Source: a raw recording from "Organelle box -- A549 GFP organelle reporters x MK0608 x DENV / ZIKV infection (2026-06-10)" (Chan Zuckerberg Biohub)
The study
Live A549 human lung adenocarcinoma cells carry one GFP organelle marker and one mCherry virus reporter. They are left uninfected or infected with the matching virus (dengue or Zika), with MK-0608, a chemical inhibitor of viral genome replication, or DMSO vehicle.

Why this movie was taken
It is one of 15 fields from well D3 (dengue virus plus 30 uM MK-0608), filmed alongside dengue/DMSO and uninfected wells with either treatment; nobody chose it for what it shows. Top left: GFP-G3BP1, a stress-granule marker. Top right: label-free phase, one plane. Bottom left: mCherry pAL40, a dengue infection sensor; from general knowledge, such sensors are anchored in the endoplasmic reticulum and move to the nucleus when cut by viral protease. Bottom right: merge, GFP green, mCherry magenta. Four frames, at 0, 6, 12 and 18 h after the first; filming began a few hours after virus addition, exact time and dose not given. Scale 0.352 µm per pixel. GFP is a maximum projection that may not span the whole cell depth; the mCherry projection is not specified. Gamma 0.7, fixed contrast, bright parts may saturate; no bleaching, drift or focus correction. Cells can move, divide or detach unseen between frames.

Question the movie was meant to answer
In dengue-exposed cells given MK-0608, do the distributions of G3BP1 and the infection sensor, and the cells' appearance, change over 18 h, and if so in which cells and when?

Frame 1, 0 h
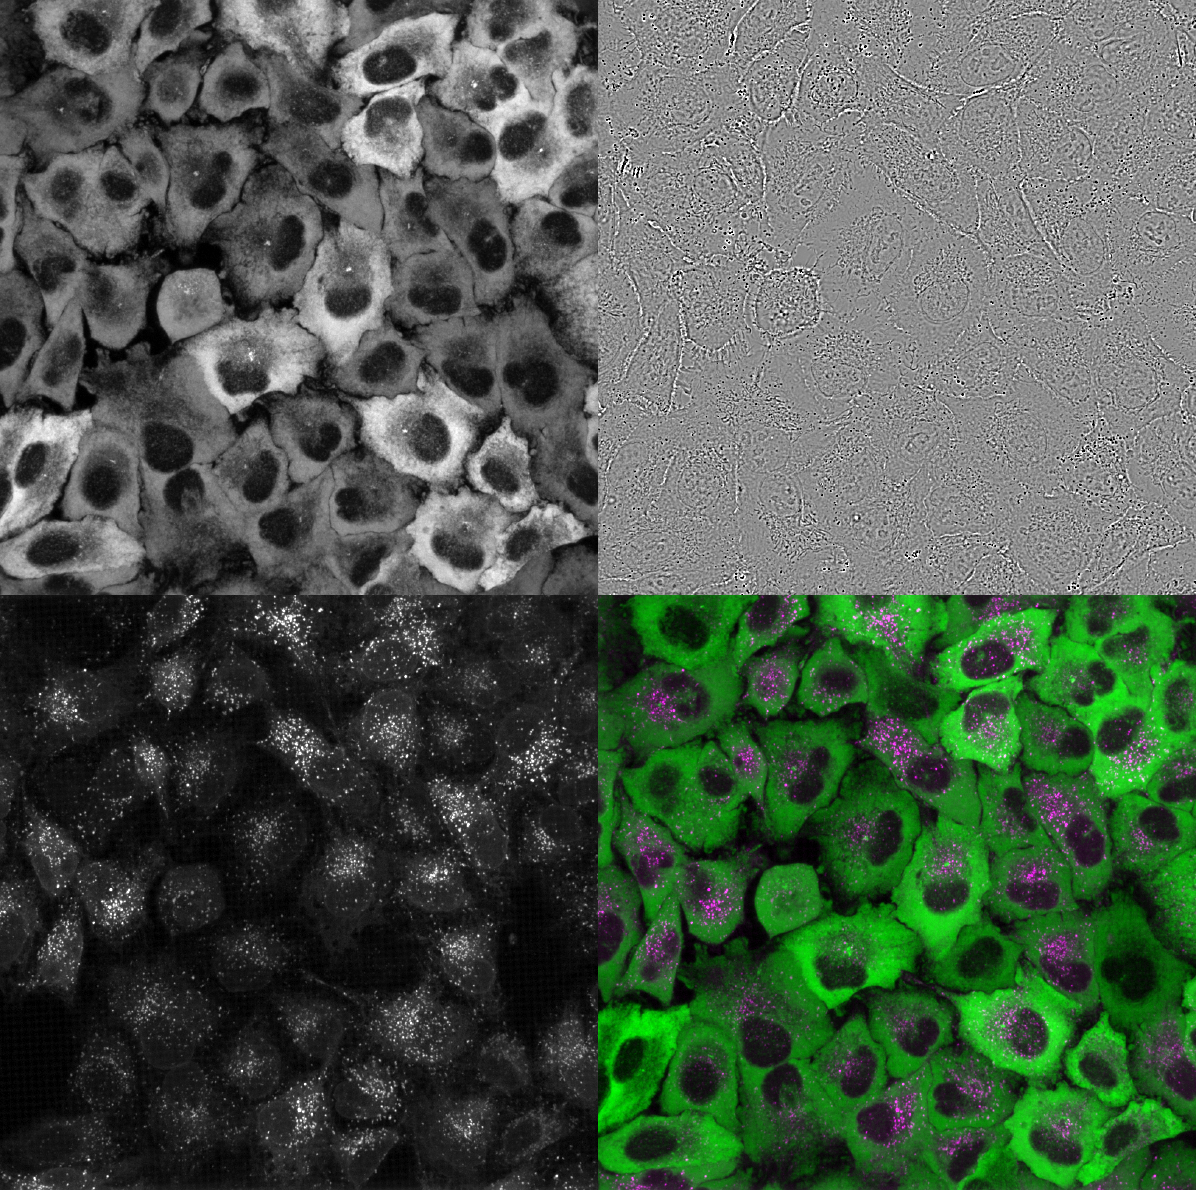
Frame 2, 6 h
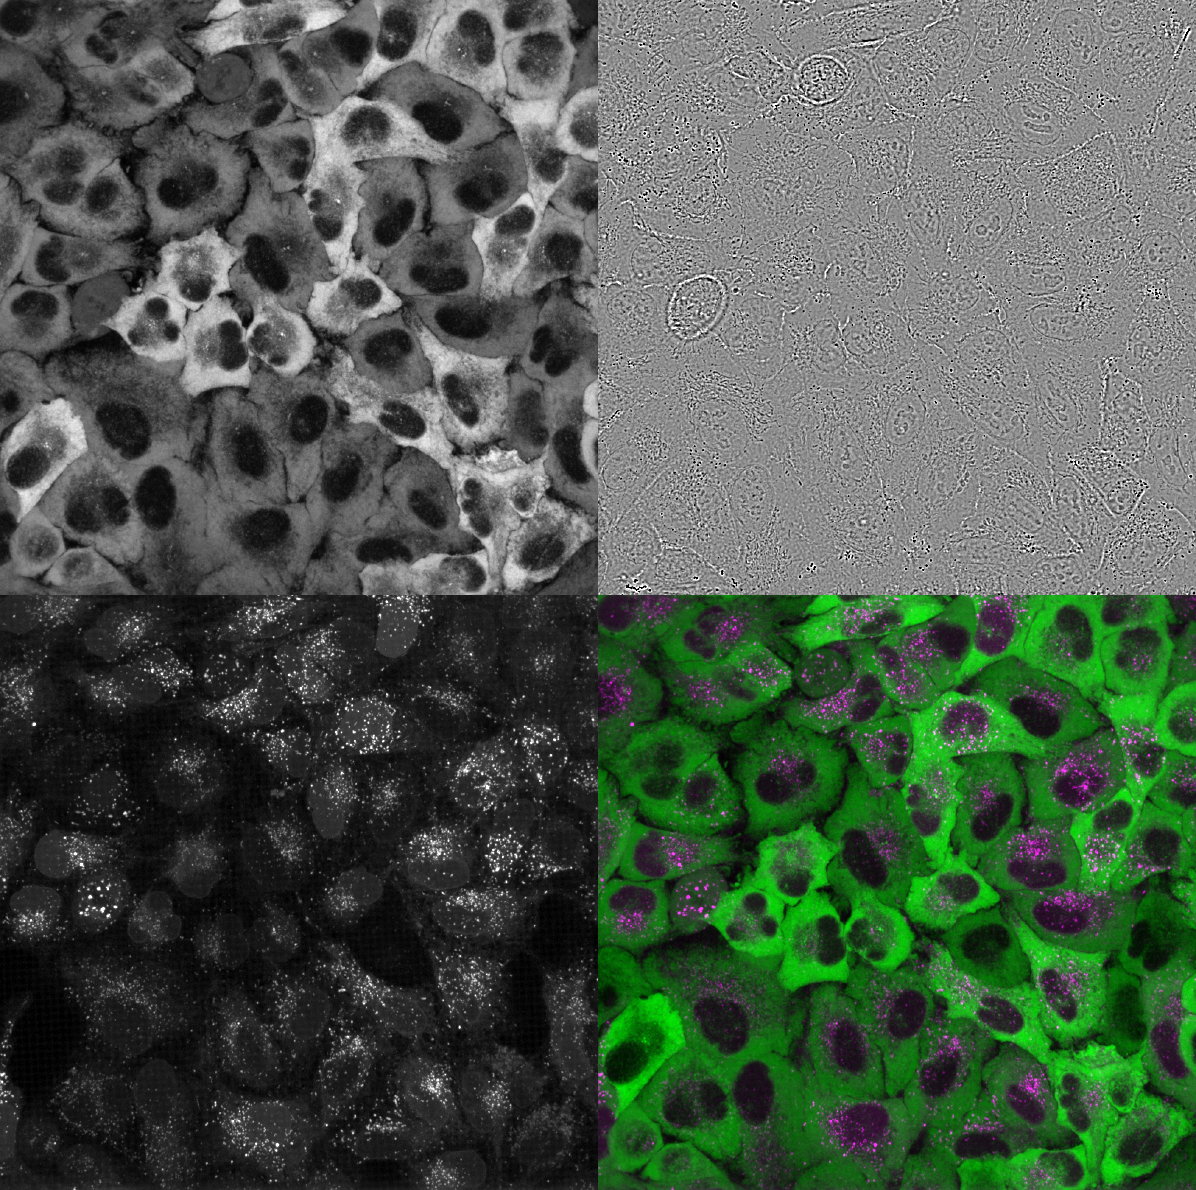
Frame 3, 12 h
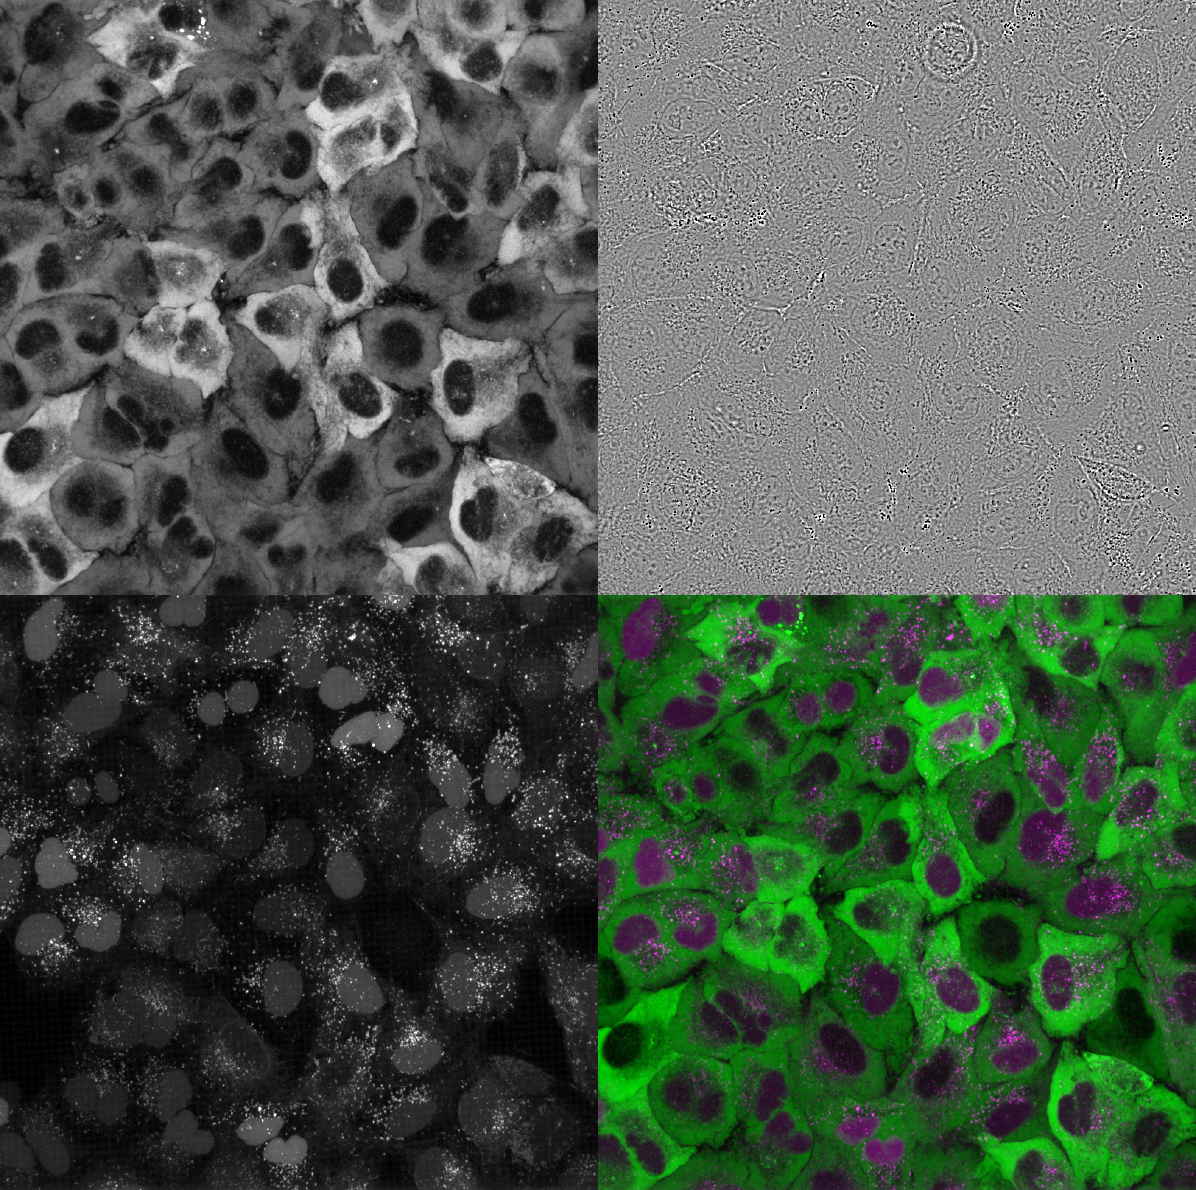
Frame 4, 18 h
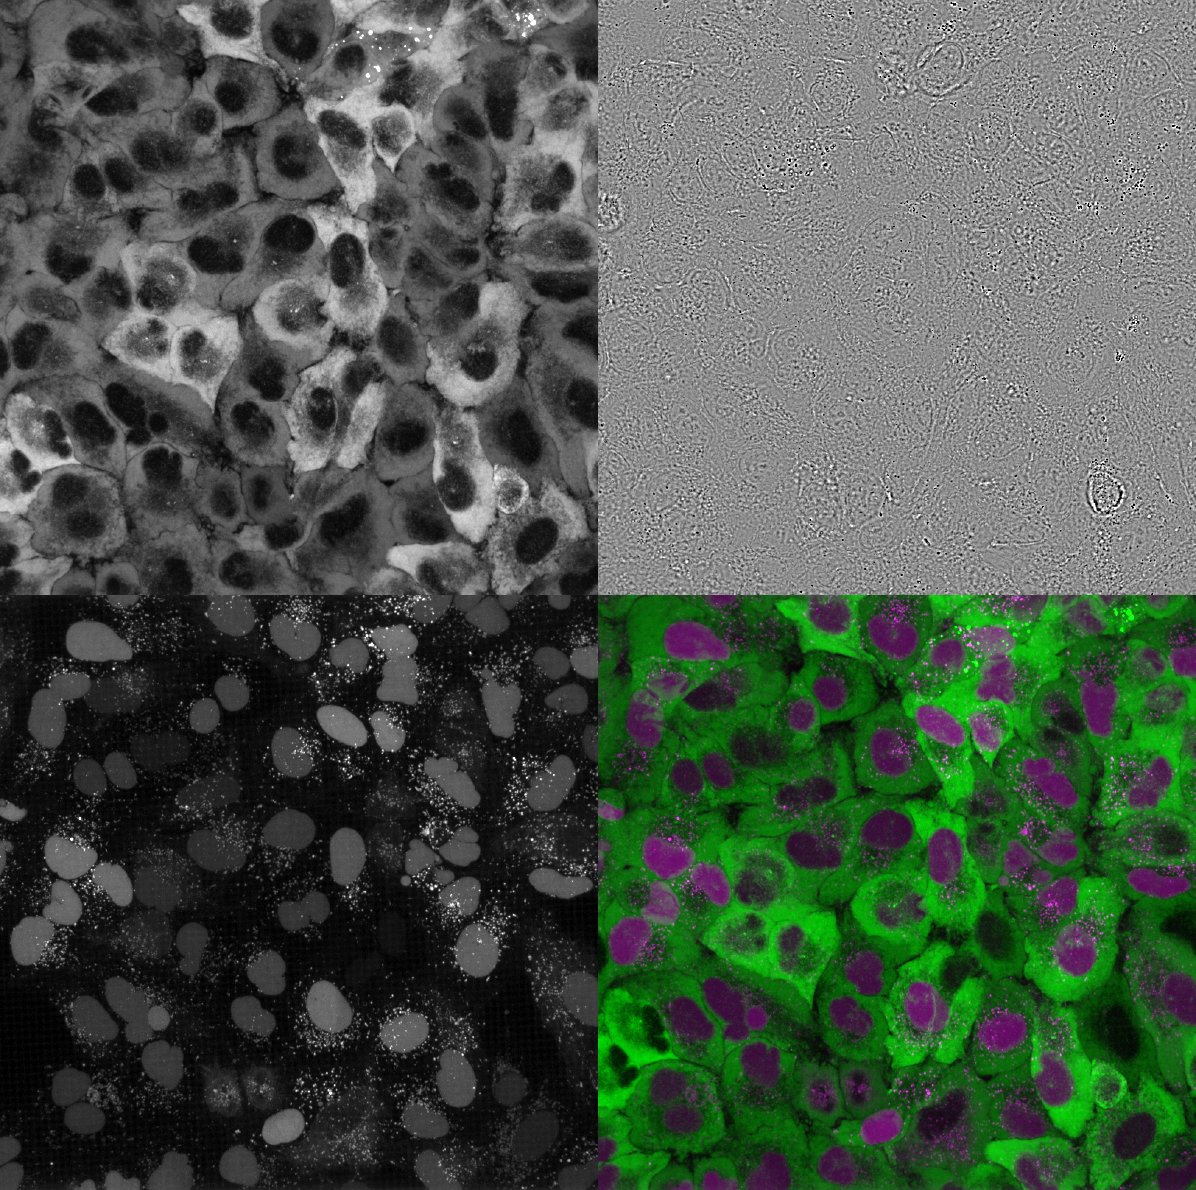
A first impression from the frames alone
Sensor release under MK-0608 looks like a delayed infection, not a blocked one. Seen: clearly filled nuclei rise from about 5% at 6 h to about half at 12 h and about 70% at 18 h, while the cytoplasmic haze fades. The notes' uninfected comparison stays near baseline, and dengue without drug reaches similar stages about 6 h earlier. Inference: a pure block of genome copying should leave only protease made from incoming genomes, so filling would be expected to level off. The continued spread suggests replication escaping the block, loss or slow activation of the drug, or a sensor so sensitive that little protease saturates it. Each cell's nuclear signal accumulates, so a rising positive fraction need not mean rising protease.

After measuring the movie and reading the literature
Dengue sensor fires hours late under MK-0608
In two fields of one dengue well given MK-0608, the protease sensor had moved into 70 of 84 scored nuclei by 18 h, roughly 6-8 h later than in two fields of one untreated dengue well, while 2 of 91 nuclei in two uninfected fields scored positive; why it is late was not tested.

What was not tested comes first. Whether the virus copies its genome in the treated cells cannot be seen in these movies, and each arm is one well. The claim kept is about the sensor.

Dengue makes its proteins as one chain cut by its own protease, NS2B-NS3. The mCherry sensor is expected to sit on the endoplasmic reticulum until that protease releases it to the nucleus. MK-0608 acts on genome copying, so an ideal block leaves only protease made from genomes that entered.

The observation holds. In the main movie, filled nuclei go from 0/28 to 3/36, 21/38 and 40/47 at 0, 6, 12 and 18 h; a second field of the well gives 0/30, 4/37, 20/43 and 30/37. In two untreated dengue fields 30/52 are filled at 6 h and 58/58 at 12 h (59/68 without the sensor filter). At 18 h, 2/91 are filled in two uninfected fields. A mask-free count gives the same order. The lag is about 6-8 h, but sampling intervals run from 2.4 to 10.6 h depending on threshold.

Projection and display are unlikely causes: all movies share them, yet arms differ, and the haze falls as nuclei fill. The mCherry projection is unspecified, so overlying cytoplasm inflates weak nuclear signal; at a loose threshold uninfected MK-0608 cells drift from 4/37 to 10/45. Absolute fractions are therefore approximate. Six-hour sampling and untracked cells limit timing.

'Delayed, not blocked' describes the sensor, not yet the virus. The argument that a pure block must level off is not strict, because released mCherry accumulates. Haze loss seems to speed up (0.023, 0.036, 0.093 per hour), but the intervals overlap in the main movie and barely separate in the second field. Fits to growing or steady protease are not decisive.

An ordinary explanation suffices: EC50 values of 5-15 uM are stated for this compound against flaviviruses including dengue (PMC4862633), so 30 uM may inhibit incompletely, and an accumulating sensor would show slowed replication as a time shift. Against this, 11 uM nearly abolished Zika antigen in Vero cells. Its potency on dengue in A549 (PMC12928577) was not visible to me. Drug timing and unequal infection remain open.

The nearest paper opened, PMC9640912, shows a related sensor starting about 8 h after infection, half-maximal near 14 h, without drug in the passages read. New here is only the course under MK-0608. The practical caution, an inference, is that late scoring of such a sensor understates the drug: the arms differ most at 6-12 h. NS3, minus-strand RNA, a dose series, replication-dead RNA and replicate wells would settle the cause.

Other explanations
1) Protease from incoming genomes only, summed by an irreversible sensor; about 20%. For: cleaved reporter can accumulate without replication, so no plateau by 18 h is required; acceleration intervals overlap in D3_13. Against: a toy fit of the drug arm prefers exponential protease (rms log error 0.024) to linear (0.125) or constant (0.198), but with one extra parameter, an assumed start and pooled unsynchronised cells; in DMSO linear and exponential tie (0.086, 0.093).
2) Drug timing: late addition, slow activation or depletion; about 15%. Timing is not in the record. With ZIKV in Vero, addition could wait until about 10 h without much loss.
3) Unequal virus dose or density between single wells; about 12%. One well per arm; against, C3_12 and C3_3 differ in nucleus number but not timing.
4) Drug slows import, cleavage or sensor production; about 2%. Uninfected MK-0608 cells keep their haze (0.037 to 0.031, no trend), though weak ratios drift up (4/37 to 10/45 above 2). This does not test cleavage itself.
5) Display, focus, bleaching or projection artefact; about 1%.

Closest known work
Nearest: PMC9640912 (opened in part): ER-anchored GFP-NLS sensor in DENV-infected U2OS; translocation starts about 8 h after infection, half-maximal about 14 h, linear rise, cleavage follows NS3. Same principle and untreated course; no drug in passages read.
PMC4862633 (opened in part): 7DMA (= MK-0608) on ZIKV; states 5-15 uM EC50 for flaviviruses including dengue; time-of-addition. Different virus and cells, no protease sensor.
PMC12928577 (opened in part): MK-0608 active on DENV2 in A549, MOI 2, 24 h, fixed antigen staining; endpoint only. A549 IC50 is in S1 Fig, not seen.
PMC5697845 (abstract only): dengue protease sensor with nuclear translocation.
Left as new: only the time course of such a sensor under MK-0608, in one well.

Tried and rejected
First GFP mask included gaps between cells, leaving 20-25% apparent negatives late in DMSO fields; replaced, checked mask-free. The sensor filter removes nuclei without signal and raises percentages; unfiltered counts are given. Some segmented outlines remain imperfect. Withdrawn after bootstrapping: that haze loss clearly accelerates, and that the treated rise is as steep as untreated. Kinetic fits were not decisive. Cells were not tracked; G3BP1 was not measured.

